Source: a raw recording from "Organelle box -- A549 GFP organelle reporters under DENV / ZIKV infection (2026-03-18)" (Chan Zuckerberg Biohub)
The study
Live human A549 lung adenocarcinoma cells, each well carrying one GFP-tagged organelle marker, are imaged every 6 hours on a spinning-disk confocal, either uninfected or after dengue or Zika virus was added. The collection records several organelles alongside label-free images under these conditions.

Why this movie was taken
It is one of 8 dengue fields with this marker, all from well C3; Zika fields (well D3) and uninfected fields (well B3) share its layout and fixed contrast. Left panel: GFP-tagged VPS35, a marker for retromer/endosomes, as a maximum projection that may not span the whole cell depth, reduced in size and shown with gamma 0.7; the brightest parts can saturate. Right panel: label-free phase of the same field, one plane. Scale 0.353 µm per pixel. There are only 4 frames, at 0, 6, 12 and 18 h after the first; filming began a few hours after virus was added, and the dose is not given. No channel reports which cells are infected. Cells can move, divide or detach unseen between frames. Bleaching, drift and focus were not corrected. Nobody chose this field for what it shows, so it may be uneventful.

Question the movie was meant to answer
In a well given dengue virus, do the VPS35-GFP signal and the cells' number, shape or phase appearance change over 18 h, or stay the same?

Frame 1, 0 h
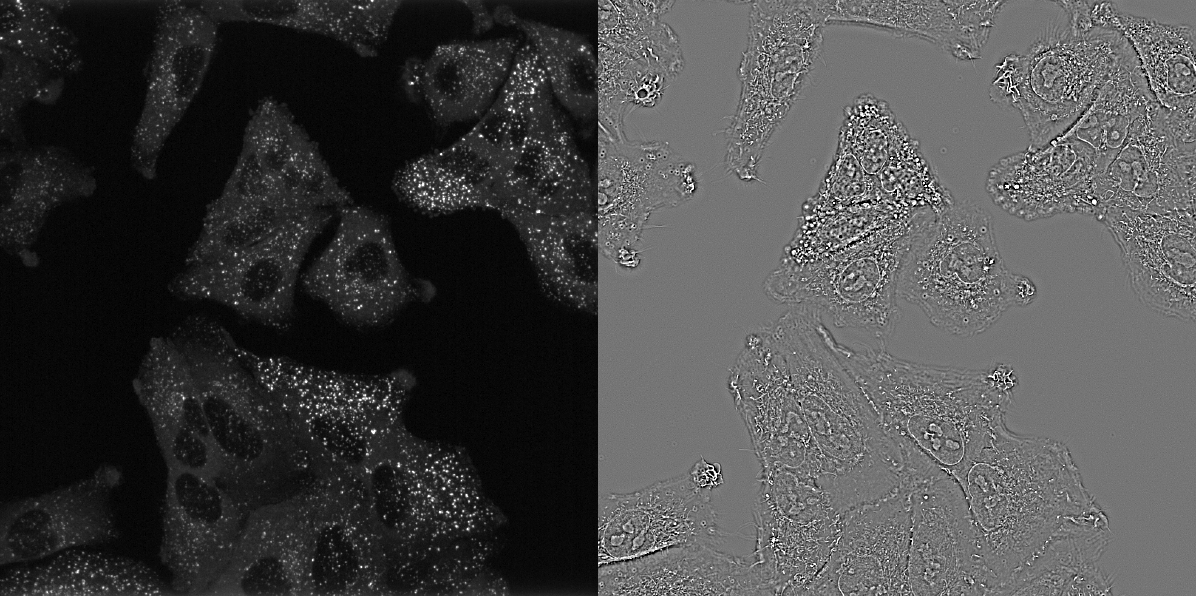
These A549 lung epithelial cells carry GFP on VPS35, the core of retromer, a coat complex that cycles between the cytosol and endosomes. On endosomes, retromer gathers receptors and transporters and sends them back to the Golgi or plasma membrane, sparing them from lysosomal breakdown. Both pools are visible here: bright puncta mark retromer-coated endosomes, a dim haze marks cytosolic VPS35, and nuclei exclude most of it.

In other cells, dengue particles enter by clathrin-mediated endocytosis and fuse mainly in Rab7-positive late endosomes within minutes (PMC2592694); replication then moves to ER membranes. Virus was added hours ago, so the first entries are probably over, and any later retromer change would more likely reflect replication or stress. Nothing here identifies infected cells.

For now the cells look healthy: flat, spread and joined in islands with open space between them. Endosomal signal already differs between neighbours. A few cells hold dense, bright puncta in the cytoplasm to one side of the nucleus, while others have sparser, dimmer ones, probably reflecting differences in expression or cell thickness. The triangular group is packed with refractile granules in phase. Those along its free edge bulge beyond the cell outline and contain VPS35 haze, so they are small surface blebs; the identity of the granules over the cell bodies is open. Larger knobs at several cell edges also contain diffuse VPS35 but few puncta, suggesting cytosol-filled protrusions that endosomes rarely enter. This variation is the baseline for judging later change.

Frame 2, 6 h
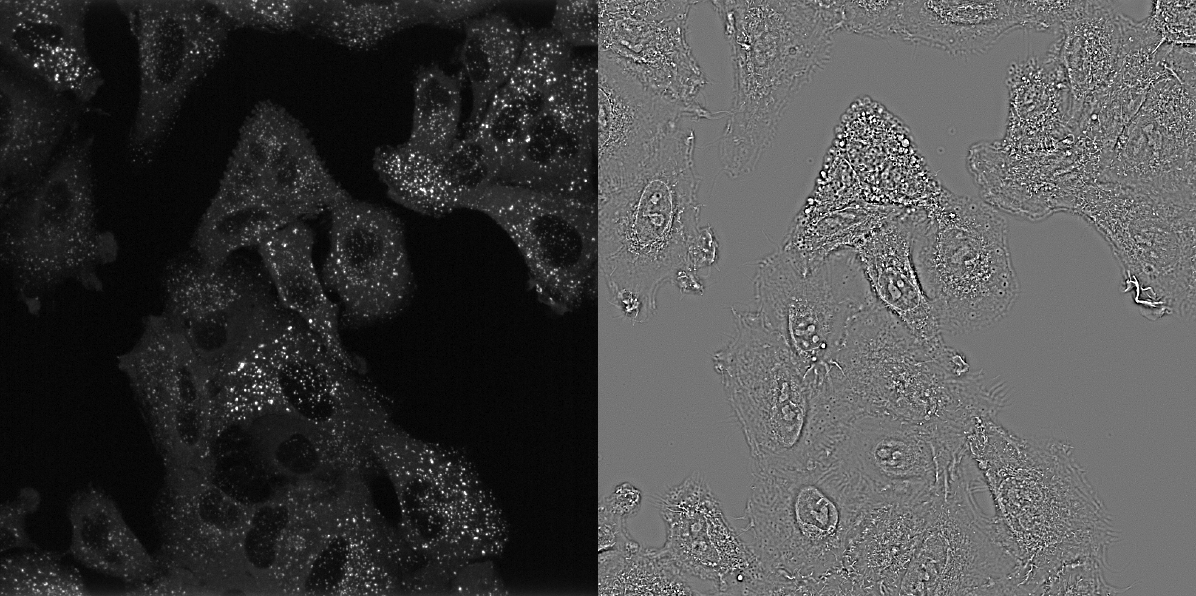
The cells are migrating and joining up rather than deteriorating. The central group and the island below it have closed the gap between them, and a narrow cell now bridges the space beside the triangular group. Actin-driven crawling probably explains this, though division could contribute, and six hours unseen makes some identities uncertain. Phase shows no widespread rounding or detachment.

Retromer keeps its basic pattern of puncta over cytosolic haze, and cells still differ strongly. The brightly punctate cell in the upper-right island keeps its endosomes packed beside the nucleus, while a thin, dimmer margin extends beyond them, probably a spreading lamella. In the lower island, what is probably the same bright cell now holds its endosomes on the side of the nucleus away from open space, suggesting repolarisation. The granule-filled triangular group still shows modest puncta.

The isolated cell has lost its knob, so these protrusions can be temporary; retraction tails are an alternative to blebs. Nothing here requires dengue, since uninfected A549 cells also migrate.

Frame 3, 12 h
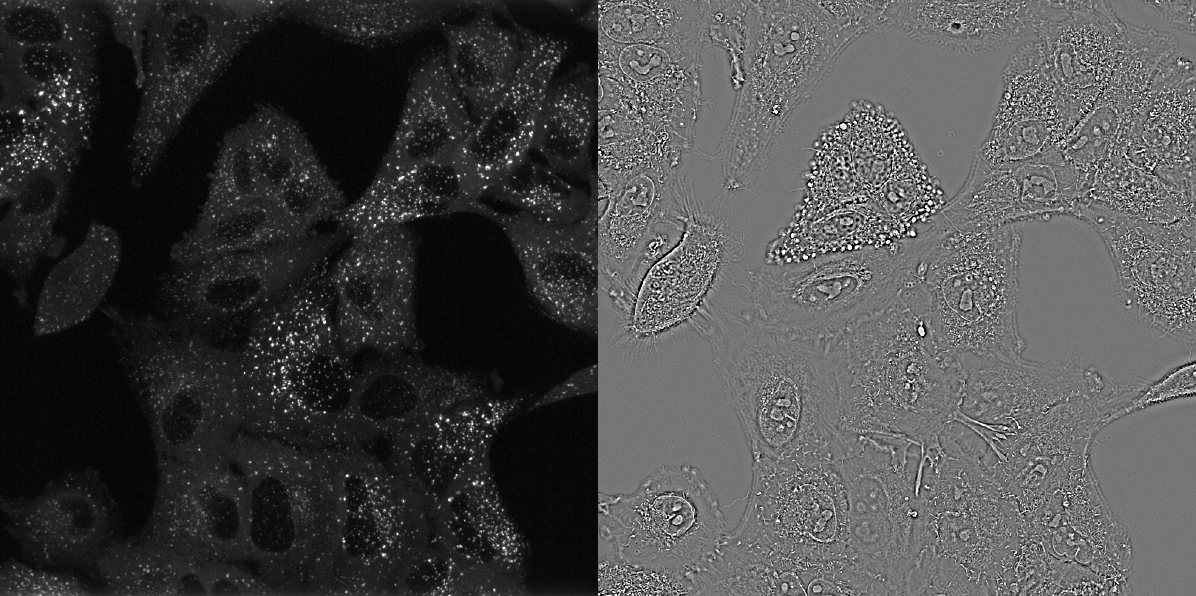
The cells are still closing up their open spaces, with cover now 63% of the field against 51% at the start, and retromer distribution travels with them rather than changing in kind. The brightly punctate cell of the upper-right island has apparently stretched across to the central cells, its endosomes filling the tapered bridge. The once-rounded neighbour beneath it is now straight-sided and joined at both ends, probably held under tension by those contacts. The central bright cell still keeps its endosomes mainly on one side of the nucleus, so that polarity has lasted six hours.

On the left, a compact spindle-shaped cell is fringed by retraction fibres and shows a fairly even VPS35 haze, few bright puncta and no clear nuclear shadow. Retraction fibres with a lost nuclear outline fit a cell rounding toward mitosis, but simple contraction and thickening, or early detachment, would look similar. In the triangular group, refractile granules still bead the edge, now in a nearly continuous rim, and the nuclei show more clearly in phase. The beads on the free edge again bulge outward and contain VPS35 haze, as surface blebs would, while puncta inside remain modest; sustained cortical blebbing therefore has no obvious retromer counterpart. Neither change identifies dengue infection, and most cells remain spread.

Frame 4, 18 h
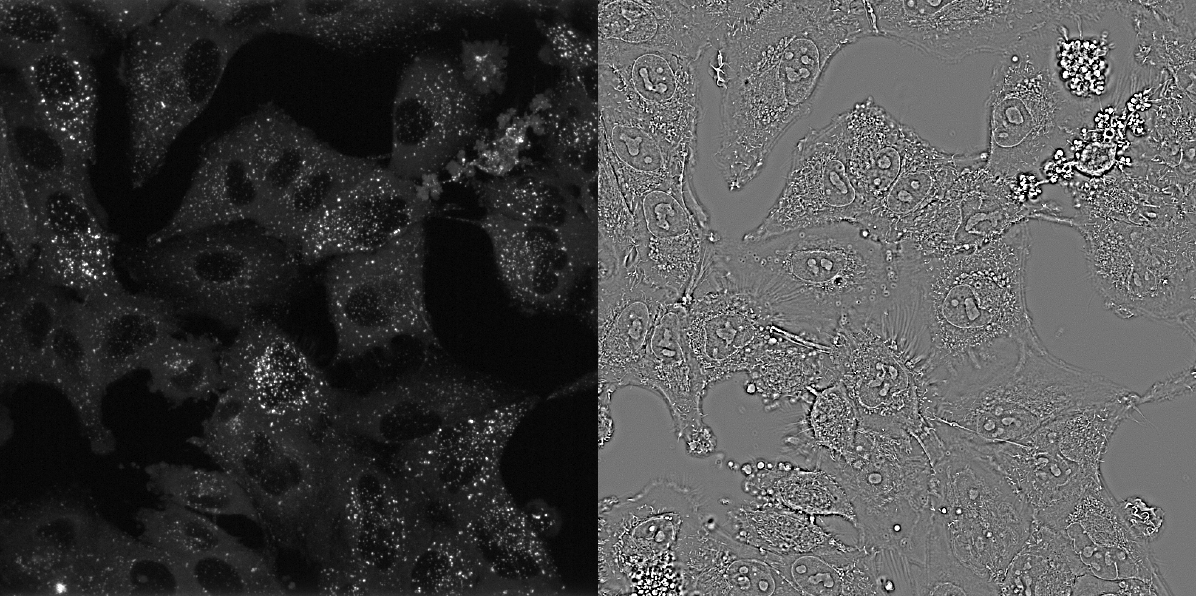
Cells are now dying or contracting in several places, while others continue to spread. Two blebbed, fragmented bodies lie where the upper-right island held spread cells at 12 h, and a third refractile cluster sits at the lower left edge. This looks like apoptosis. The outer blebs hold diffuse VPS35, but the condensed body of the larger corpse is brighter than its living neighbours and full of bright clumps, so VPS35 is crowded together there rather than simply dispersed. Dengue could cause such death, but so could stress or turnover, and nothing marks infection.

The left margin of the lower island has pulled back: cells there are compact with ragged, beaded edges, and a new gap has opened where cells had been joined. Cells on the left now bridge toward it. The spindle-shaped cell is no longer recognisable; two close-set nuclei near its former place could be its daughters, but migrating cells are equally plausible.

The triangular group has lost most of its refractile beads and spread into a broad sheet, enlarged by the brightly punctate cell that has now joined it from the upper-right island. Blebbing there was reversible, not a step toward death.

The central bright cell's endosomes have gathered closer, around or over its nucleus (median distance about 11 µm, from 17 µm at 12 h), as the cell itself contracts. Retromer still coats discrete endosomes in survivors, but they are sparser: about 42 bright puncta per 1000 µm² of cell area, against 51 at 12 h and 59 at 0 h. Spreading, dimming or the arrival of dimmer cells could contribute.

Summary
Retromer, marked by VPS35-GFP, cycles between cytosol and endosomes, where it rescues receptors and transporters from lysosomal breakdown. Surviving cells kept discrete puncta over a cytosolic haze that mostly spares nuclei for 18 h, but the puncta became sparser. Signal varied strongly between neighbours from the start.

The larger changes were in cell shape and contact. Cells covered 51% of the field at 0 h and 67% at 18 h. By 6 h the central and lower groups had joined; by 12 h a punctate cell bridged from the upper-right island, and by 18 h it had joined the central sheet. In the central bright cell, endosomes lay to one side of the nucleus through 12 h, then gathered around or over it at 18 h.

The triangular group was beaded with refractile surface blebs through 12 h, then spread and lost most of them by 18 h. At 18 h three clusters of blebbed or refractile remains were present, suggesting apoptosis, and the left margin of the lower island had contracted, opening a gap.

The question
The movie answers partly. VPS35 shows no wholesale loss or dispersal. Bright puncta per cell area do fall, from about 59 to 42 per 1000 µm² (29%), without a change in punctum width that would suggest defocus. Two other dengue fields from this well fall 20% and 16%; three uninfected fields change by -3%, +13% and -3%. Scaling each punctum to its local haze shrinks the dengue falls to 17%, 4% and 2%, so dimming explains much of the difference. With one well per condition, possibly overlapping fields and unknown infection, this is a lead rather than an effect of dengue.

Shape and phase do change: cells spread and join, then dying cells and contracted edges appear at 18 h. The uninfected fields reach about 78% cover by 18 h, against 56-67% in the three dengue fields, although starting cover varied. Net cell number here is uncertain, because cells crossed the field edges. Refractile remains also appear in another dengue field at 18 h; an uninfected field holds a smaller, ambiguous cluster. Blebbed granular cells occur without virus too. Late death is compatible with infection but not specific to it.

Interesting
1. The triangular group's surface blebs disappear as it spreads between 12 and 18 h. Edge beads contain cytosolic VPS35 and bulge beyond the outline, which supports blebs over vacuoles or lipid droplets; granules over the cell bodies are less certain. Falling cortical contractility or firmer adhesion could end the blebbing. A membrane dye with a myosin marker, imaged every few seconds, would test this.

2. The central bright cell's endosomes gather toward the nucleus at 18 h. The cell also contracts, so this may be passive crowding or microtubule-based transport. Confidence is moderate, since identity across gaps is inferred. Minute-scale volumetric imaging with a microtubule-organising-centre marker, with and without microtubule disruption, would test it.

3. Puncta thin out more in the dengue fields than in the uninfected ones. Retromer leaving endosomes, lower VPS35 levels, flatter cells or uneven bleaching could each do this. Confidence is low. Replicate wells with volumetric counts per cell, a second endosome marker and staining for dengue antigen would show whether infected cells differ from their neighbours.

